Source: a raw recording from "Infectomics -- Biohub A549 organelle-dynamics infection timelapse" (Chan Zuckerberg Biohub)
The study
Live A549 human lung adenocarcinoma cells carrying fluorescent reporters were imaged in 3D over time on Mantis, a combined label-free and light-sheet microscope, under three conditions: uninfected (well B2), dengue virus at MOI 5 (B3) and Zika virus at MOI 5 (B4), 81 fields each. The collection pairs organelle reporters with label-free images during infection.

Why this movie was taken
It is one of the 81 Zika fields, not chosen for what it shows, and may be uneventful. Left panel: fluorescence, green = CAAX-mScarlet (plasma membrane), magenta = H2B-IFP (nucleus). Right panel: label-free phase of the same field, one plane. 11 frames, 120 min apart, 5 to 25 h after infection (taking the archive's 'hours post perturbation' as the first frame); virus was added before filming. 0.260 µm per pixel. No channel reports which cells are infected. Fluorescence is a projection that may not span the cells' whole depth, shown with gamma 0.7 and fixed contrast; the brightest parts can saturate. Bleaching, drift and focus are uncorrected. Fields of one well can overlap, so they are not independent replicates.

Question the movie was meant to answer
In a well given Zika virus, what happens to the cells' shape, membranes, nuclei and number between 5 and 25 h, if anything?

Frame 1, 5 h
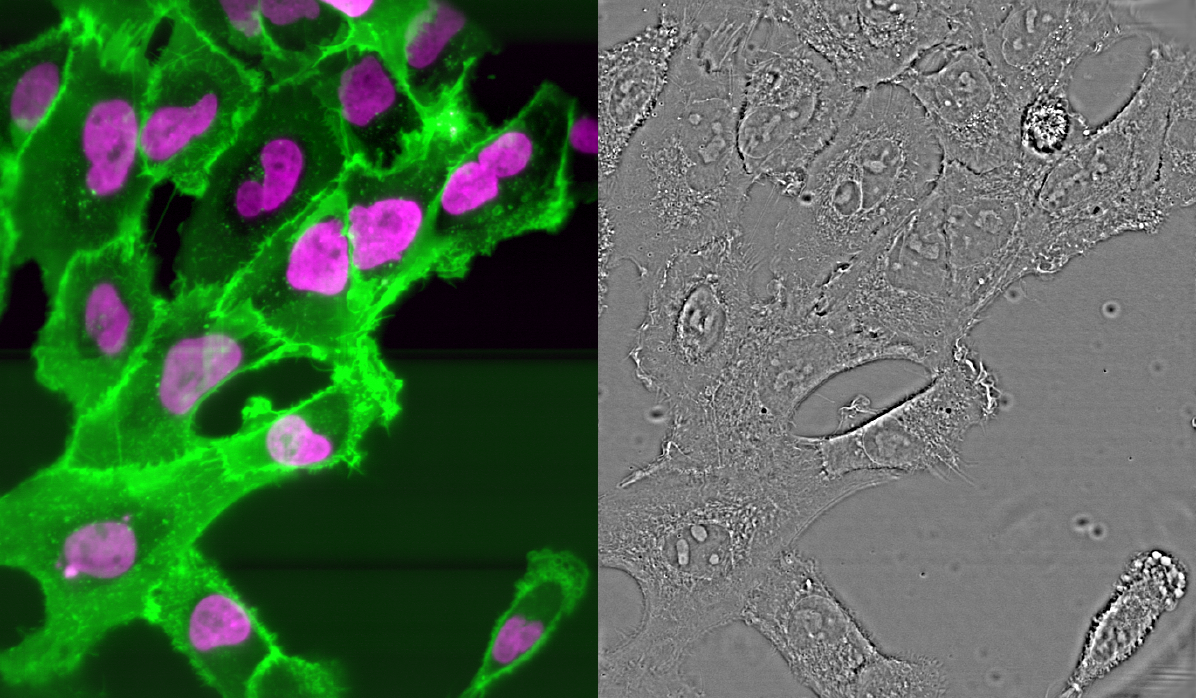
These A549 cells are lung-derived epithelial cells that spread on the substrate, adhere to neighbours, crawl and divide. CAAX-mScarlet, anchored by its lipid tail to the inner leaflet, outlines the plasma membrane and its protrusions; H2B-IFP marks chromatin. In other work, Zika enters by endocytosis, translates its RNA genome at the ER and remodels those membranes near the nucleus into replication sites, and progeny are typically released from roughly half a day onward. The experiment asks whether that burden, or the innate response to it, alters shape, adhesion, division or survival.

At 5 h the population still looks like a healthy, sub-confluent epithelial sheet. Cells lie flat with interlocking, membrane-rich borders, and those at the free edge extend ruffles and fine spikes into open space. All the clearly visible nuclei are in interphase, with phase-visible nucleoli and no condensed mitotic chromosomes. Several are lobed or indented. One interior nucleus has a smaller, dimmer second lobe with its own outline and nucleolus in phase, and another has small chromatin bodies beside it, probably micronuclei or blebs, common in this aneuploid line. One detached-looking granular sphere holds only a few small H2B specks, so it is probably the remnant of a cell that died before filming. A lone elongated cell has a vesicle-rich end. None of this identifies infection. The paler lower nuclei reflect a raised background across imaging tiles, not chromatin change.

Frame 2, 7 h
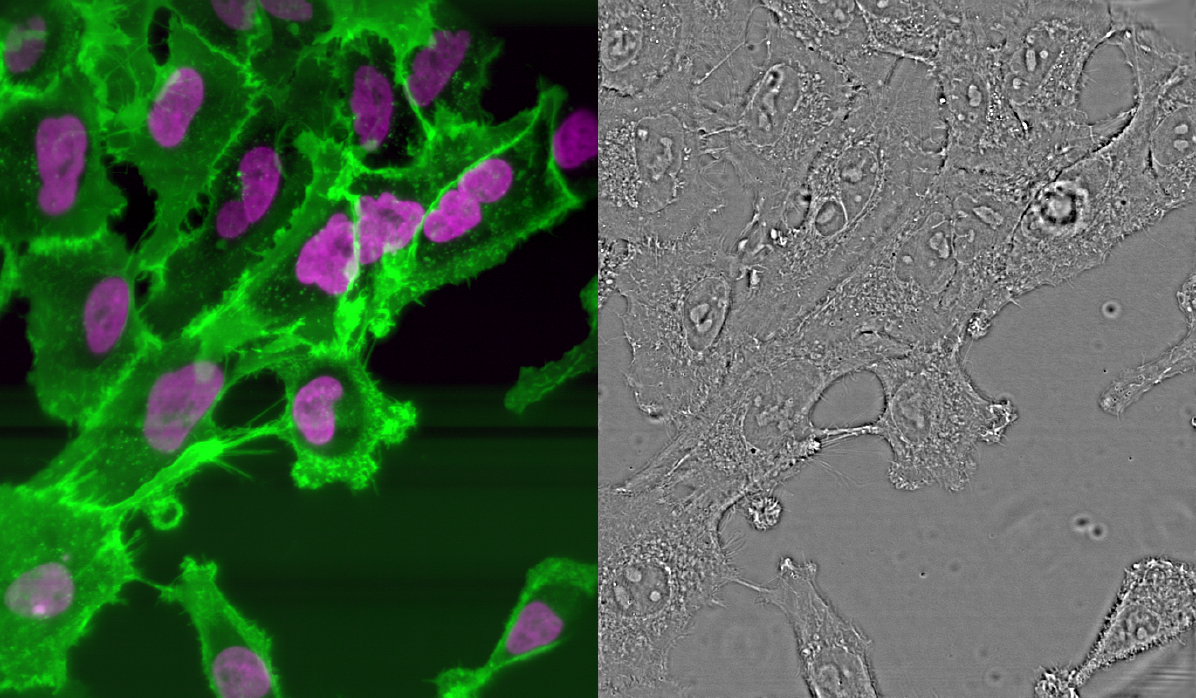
The cells are crawling and rearranging their contacts, with no clear sign of virus-driven damage. The most active cell, beside the oval gap, has changed from a wedge stretched along its neighbour into a broadly spread cell with a ruffled, spiky front facing open space, probably through Rac- and Arp2/3-driven actin assembly. As it and the large cell below the sheet move apart, their shared border is drawn into thin strands and trailing spikes, probably retraction fibres still held by adhesions. The lower elongated cell also pulls away, leaving one fine tether.

Two touching nuclei in the sheet's interior have gone from smooth to lobed outlines. Their nucleoli remain visible in phase, so this looks like nuclear deformation, perhaps from cytoskeletal tension or envelope slack, rather than mitosis. A small granular, membrane-ringed sphere without chromatin now sits at the sheet margin, perhaps debris or a shed bleb. No tracked cell divides or dies. Uninfected A549 cells also move this way, so infection cannot be inferred.

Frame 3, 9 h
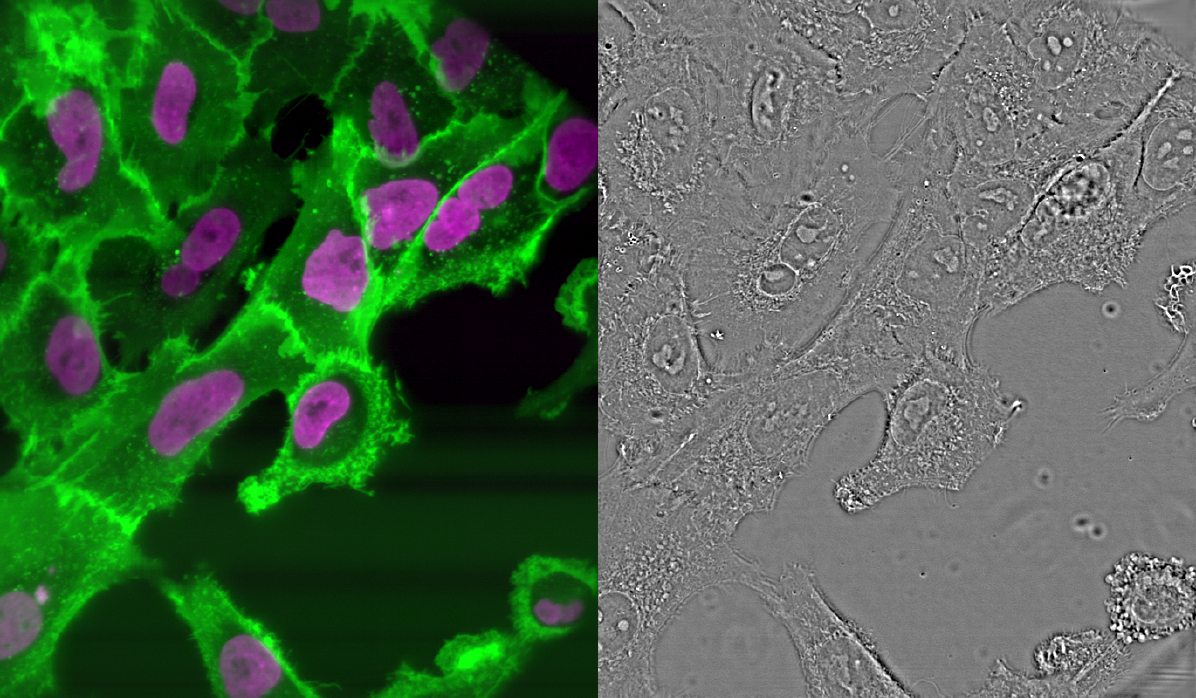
The cells are still remodelling their adhesions and fronts, and the clearest change is in the isolated cell below the sheet. It has contracted from a spread teardrop into a compact, granular body, its nucleus now crescent-shaped, while a membrane-rich mass persists along its tail. Its total H2B signal also fell to about a third, so part of the nucleus may have risen out of the imaged depth and the crescent may be a partial view. Cycles of tail retraction could do this; early stress or pre-mitotic rounding are possible, but chromatin has not visibly condensed or fragmented.

The kidney-nucleus cell has released the strands enclosing the oval gap, opening it to free space, and has grown a blunt, ruffled protrusion. The lower elongated cell has broadened its link to its neighbour, so its earlier pulling away was temporary. Within the sheet, spreading cells have closed one gap while others have opened.

The two lobed nuclei have partly smoothed, which supports reversible mechanical deformation. Another interior nucleus keeps the smaller, dimmer second lobe it has had since 5 h, with its own nucleolus, so this looks like a stable multilobed or binucleate state rather than a new deformation. No division or clear death is seen.

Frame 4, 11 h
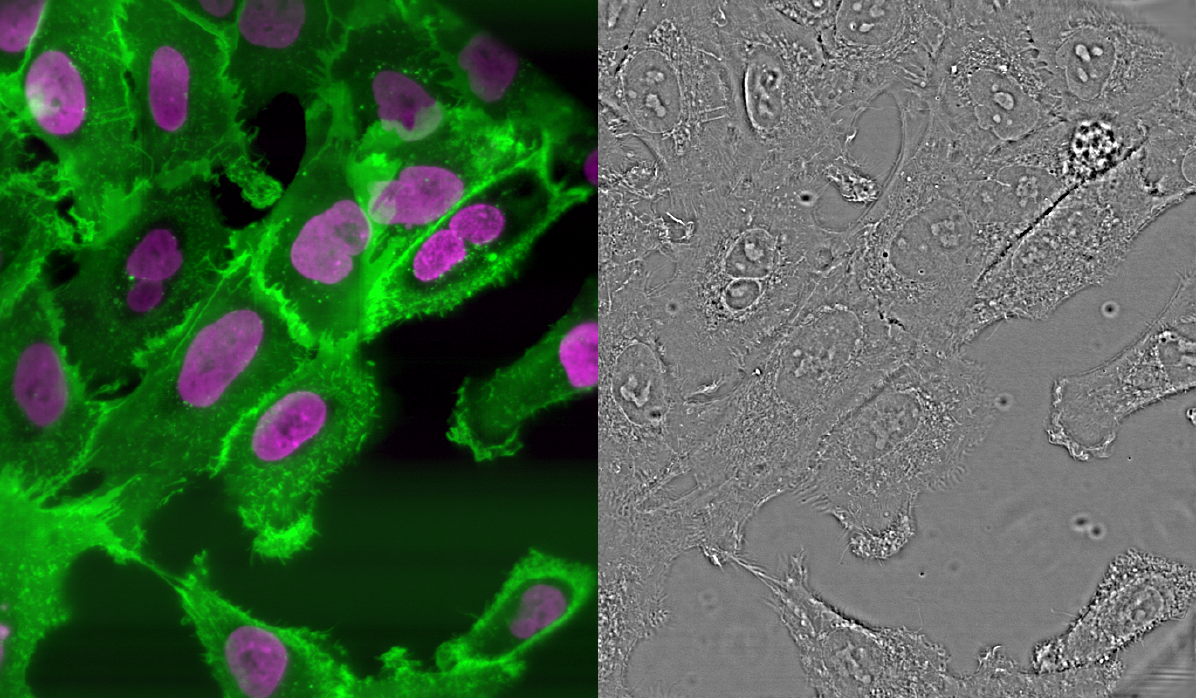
The cells are still cycling between contraction and spreading, and the isolated cell below the sheet shows the contraction was reversible. It has stretched out again and its crescent nucleus is oval, so death or pre-mitotic rounding at 9 h now looks unlikely. The kidney-nucleus cell has also flattened, broadening against its neighbour and filling the notch between them while its nucleus becomes oval. This suggests spreading relieved whatever was indenting the nucleus. Another cell has crawled in from the edge of the field with a ruffled lamella facing open space, and a ruffled flap now projects into the widening gap inside the sheet.

Nuclear deformation continues: one of the two nuclei that became jagged at 7 h is now deeply cleft. The two-lobed nucleus at the free edge is more constricted, its H2B is coarsely speckled and its nucleoli are indistinct in phase, so it is probably entering prophase, although focus could contribute. The compact, vesicle-filled body near it, with only faint H2B specks, is probably the dead-cell remnant seen at 5 h. No division or new death is visible, nor any clear virus-specific change.

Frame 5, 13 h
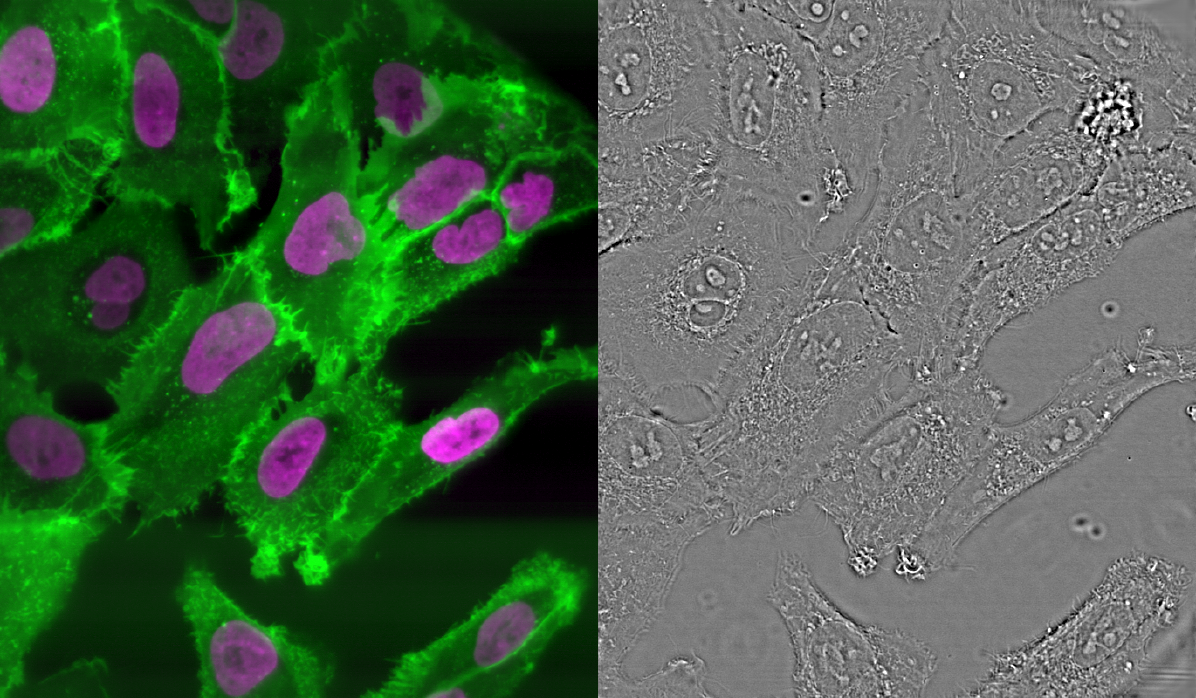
The cells are still migrating, and the one that entered from the field edge has travelled far enough to make a new contact. Its nucleus followed the ruffled front, and it now lies stretched against the kidney-nucleus cell, with a thin tail behind and a membrane tuft at its leading tip. Elsewhere the sheet has largely closed the oval gap, while the lower cell has lost its strands to the sheet.

At the free edge, the two-lobed nucleus with coarse H2B has given way to two lobed nuclei separated by a membrane border, both with nucleoli. This is most likely the first division: together the two carry about as much H2B signal as the speckled nucleus did at 11 h, each roughly half, which fits two daughters better than a neighbour moving in. Lobed nuclei are common in early G1. Mitosis itself fell between frames.

The interior nucleus with a second lobe since 5 h now has granules all the way round it. They lay mostly to one side before, so organelles have probably gathered as the cell flattened; Zika remodels this region, but in HeLa cells its perinuclear compartments grow mainly from about 16 h [PMC10754076], and stress can look similar. The nucleus that was deeply cleft at 11 h is a different one and is already less indented. No new death is visible.

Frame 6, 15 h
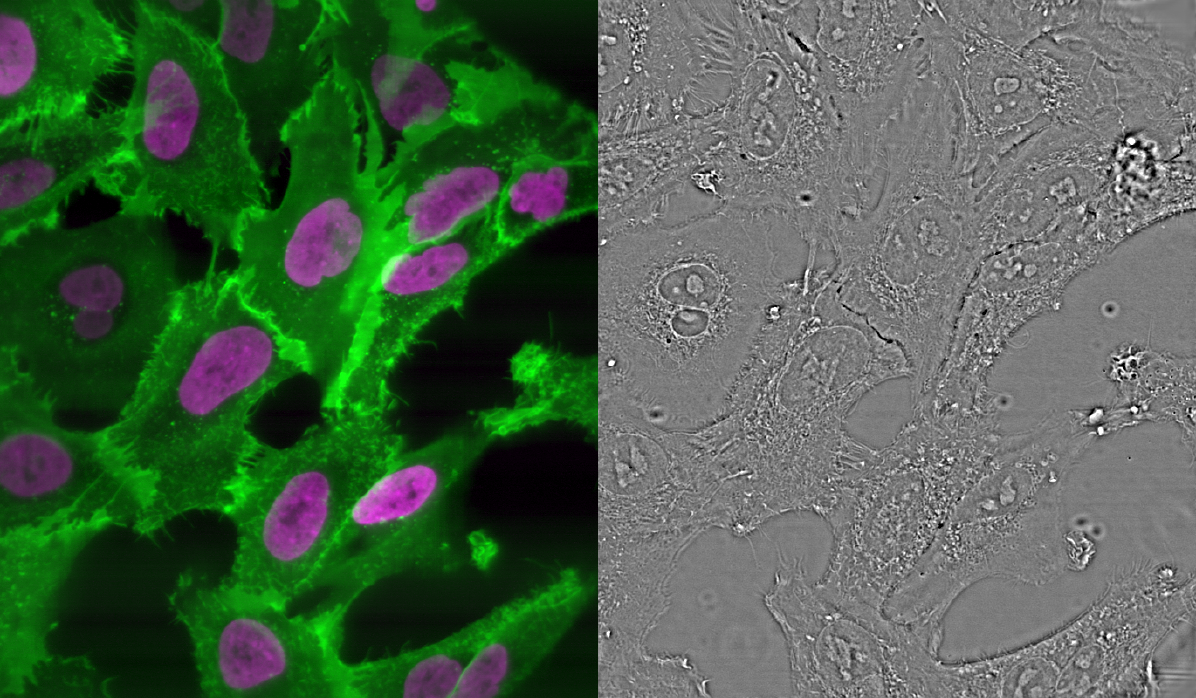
The incoming cell has kept migrating inward, and its crawling has now become spreading. Its nucleus has advanced past its old position beside the kidney-nucleus cell, and its narrow body has fanned into a thin lamella that bridges to the formerly isolated cell below. New contacts and flattening at once suggest that adhesion and actin-driven protrusion still work. Its dwindling tail meets a ruffled edge, probably another cell's, entering from the margin. The membrane tufts at the old tip are gone, and a similar tuft, not necessarily the same one, lies in open space. Elsewhere a triangular gap has opened as neighbours retract.

Of the two probable daughters, one nucleus has smoothed and the other remains lobed, which fits nuclei reshaping in early G1.

The interior nucleus with two lobes remains tightly ringed by granules in a broad, flat cell. Its lobing is not progressive, because both lobes and their nucleoli have been there since 5 h; what has changed is the granule ring and a fading H2B signal. Stress, flattening or infection could gather organelles this way. The nucleus that was deeply cleft at 11 h keeps only a shallow notch, as reversible deformation predicts. No new death is visible.

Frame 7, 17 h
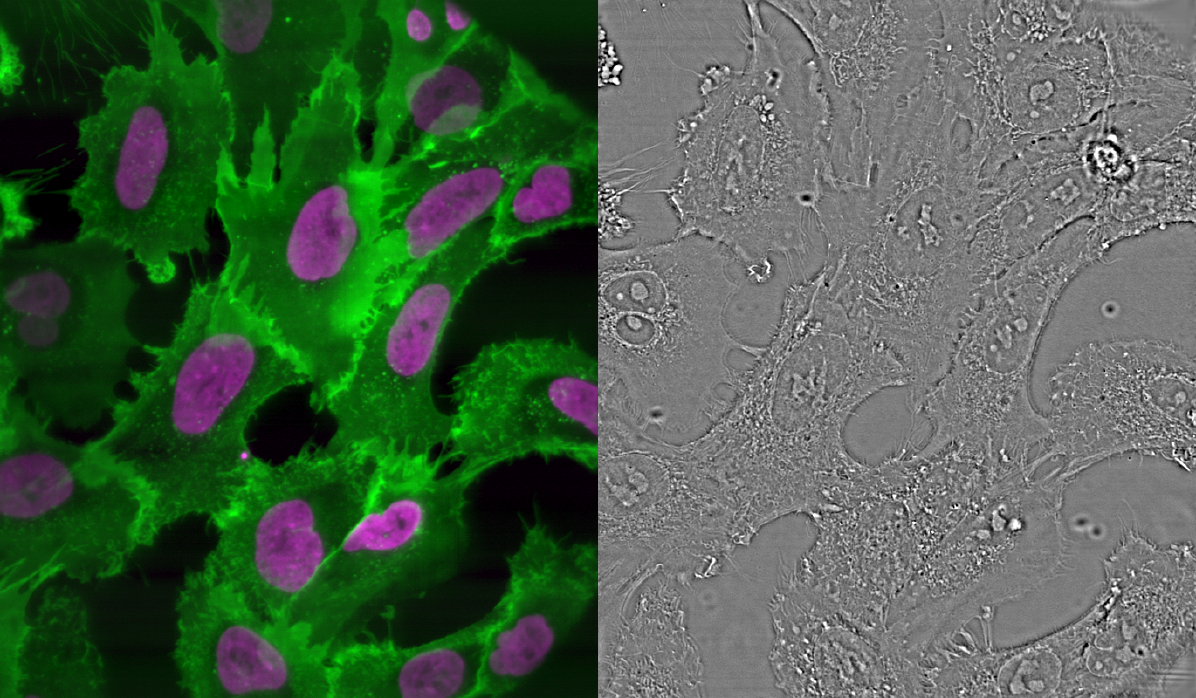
The sheet is losing contacts at one side while spreading continues at the other. The upper-left cell has separated from its left-hand neighbours, whose nuclei have left the field, and fine strands, probably retraction fibres, mark where they withdrew. Its link to the cell below has also gone, leaving a curled, ruffled tip. Myosin-driven contraction overcoming adhesion could explain this, as in ordinary migration.

The flat cell with the two-lobed nucleus has shifted outward, and its edge now forms smooth arcs between remaining attachments, suggesting tension on pinned adhesions. Its granule-ringed nucleus persists without visible chromatin condensation or fragmentation. Its total H2B signal has fallen to about a third of its 7 h value while neighbouring nuclei kept most of theirs, so bleaching alone does not explain the dimming. The H2B outline has also blurred, so the very flat nucleus may lie partly outside the imaged depth.

On the opposite side, the ruffled edge proves to belong to a cell whose nucleus has followed it into view, spreading a broad lamella. Two small chromatin bodies at the top edge could be fragments or small nuclei, so neither division nor death is established. Zika could weaken adhesion, but simultaneous spreading elsewhere argues against sheet-wide collapse.

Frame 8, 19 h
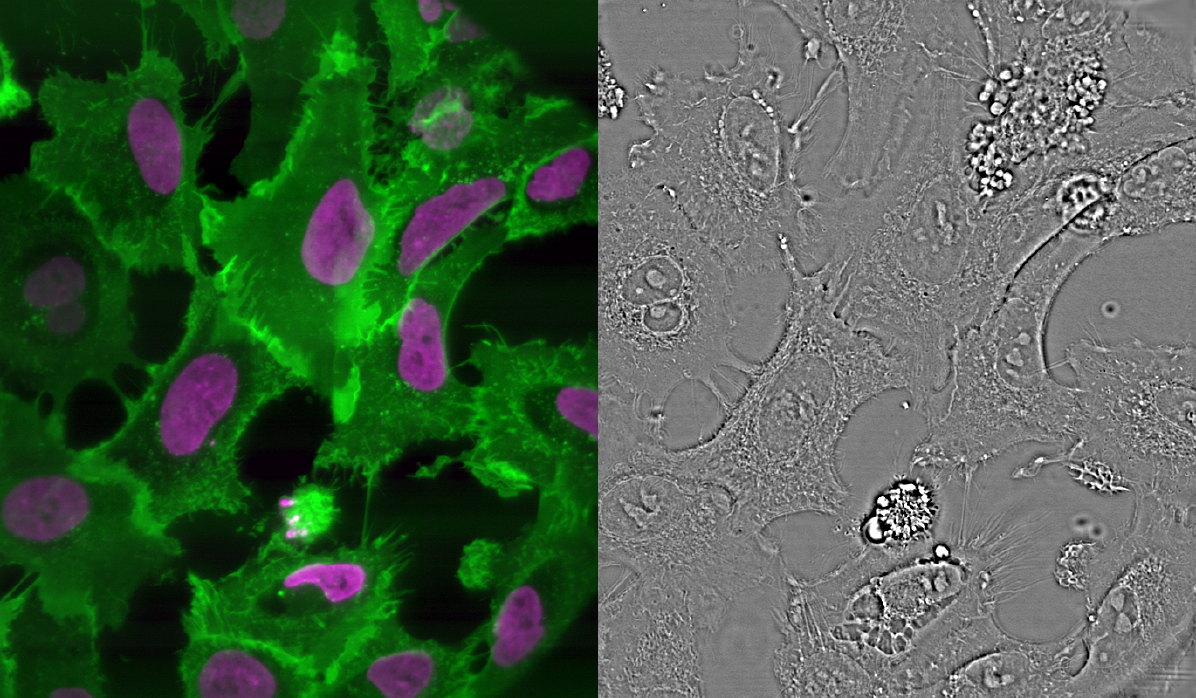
The first clear death since filming began has occurred, and it was fast. Of two neighbouring cells below the gap that opened at 15 h, one has collapsed within two hours from a spread cell with an intact nucleus into a small, detached-looking sphere with ragged membrane and bright, compact H2B fragments. That looks like apoptosis: caspase-driven chromatin fragmentation and actomyosin contraction. The larger, dimmer nucleus is probably the one lost, since the survivor keeps the brighter H2B.

The survivor has a crescent nucleus wrapped around a vacuolated cytoplasm, with large, clear vacuoles seen in phase. Zika causes massive ER-derived vacuolation in fibroblasts, astrocytes and HeLa cells [PMC7697661], but swollen endosomes or engulfed debris could look similar. Membrane patches without nuclei lie nearby, probably torn-off lamellae.

At the upper edge, another cell's region is now crowded with refractile spheres around a dim, mottled nucleus that has shrunk by about a quarter in area, probably a second cell dying. Meanwhile, the upper-left cell has spread back toward its neighbours, and the two-lobed nucleus persists within its granule ring. Damage is therefore cell by cell, consistent with uneven infection, though this movie cannot show that Zika caused it.

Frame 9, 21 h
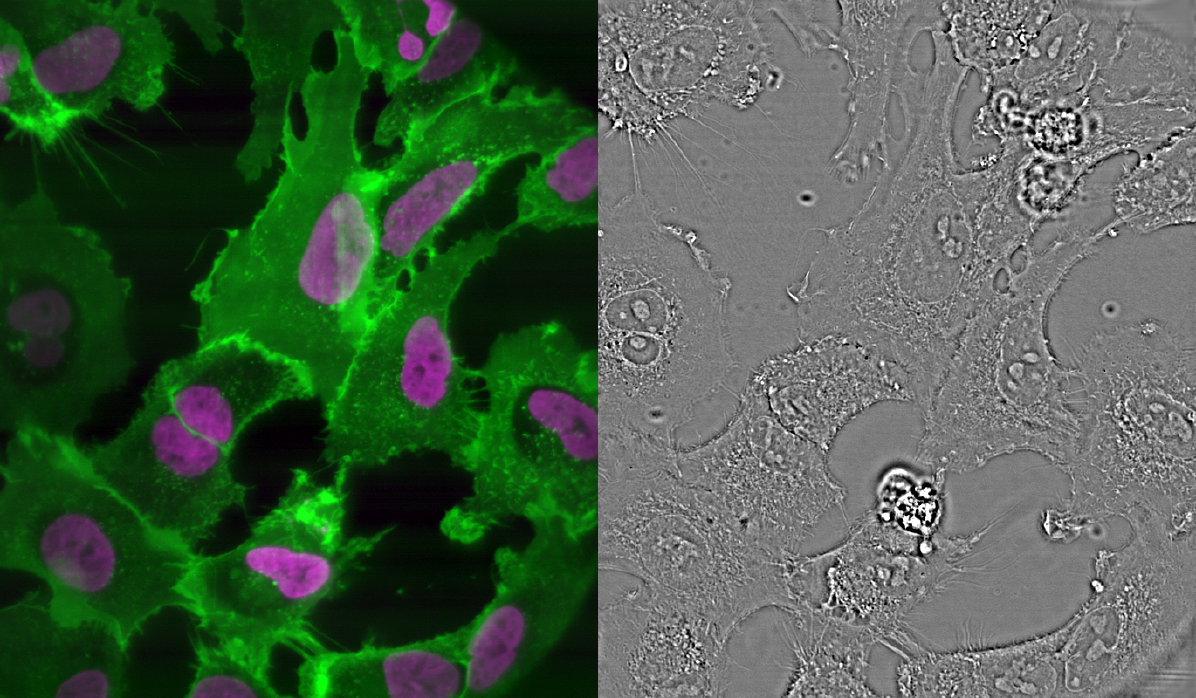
The sheet is still proliferating as well as losing cells. The cell left of the gap has divided: its single large nucleus has given way to two smaller ones pressed together across a fresh, membrane-rich border, with the same combined H2B signal. Mitosis, cytokinesis and respreading all fit between frames, so this cell was not blocked in the cycle, though whether it was infected is unknown.

The upper-left cell has probably withdrawn toward the corner, its nucleus moving about 30 µm and leaving long retraction fibres across the ground it vacated. Its departure opens a broad gap and leaves the two-lobed-nucleus cell with a smooth, free edge.

The survivor beside the corpse has lost most of its large clear vacuoles and its nucleus has filled out, which weakens Zika-induced vacuolation and suggests a transient endosomal or stress response. The corpse's H2B fragments are fewer and fainter, perhaps degraded or partly out of view.

At the upper edge, the mottled nucleus has vanished and the scattered spheres have drawn into a compact clump, which supports a second death there. A second clump beside it is probably the old remnant present since 5 h. Nearby, one of the two small chromatin bodies trails a thin H2B strand, perhaps a chromatin bridge, which favours small nuclei from an earlier faulty division.

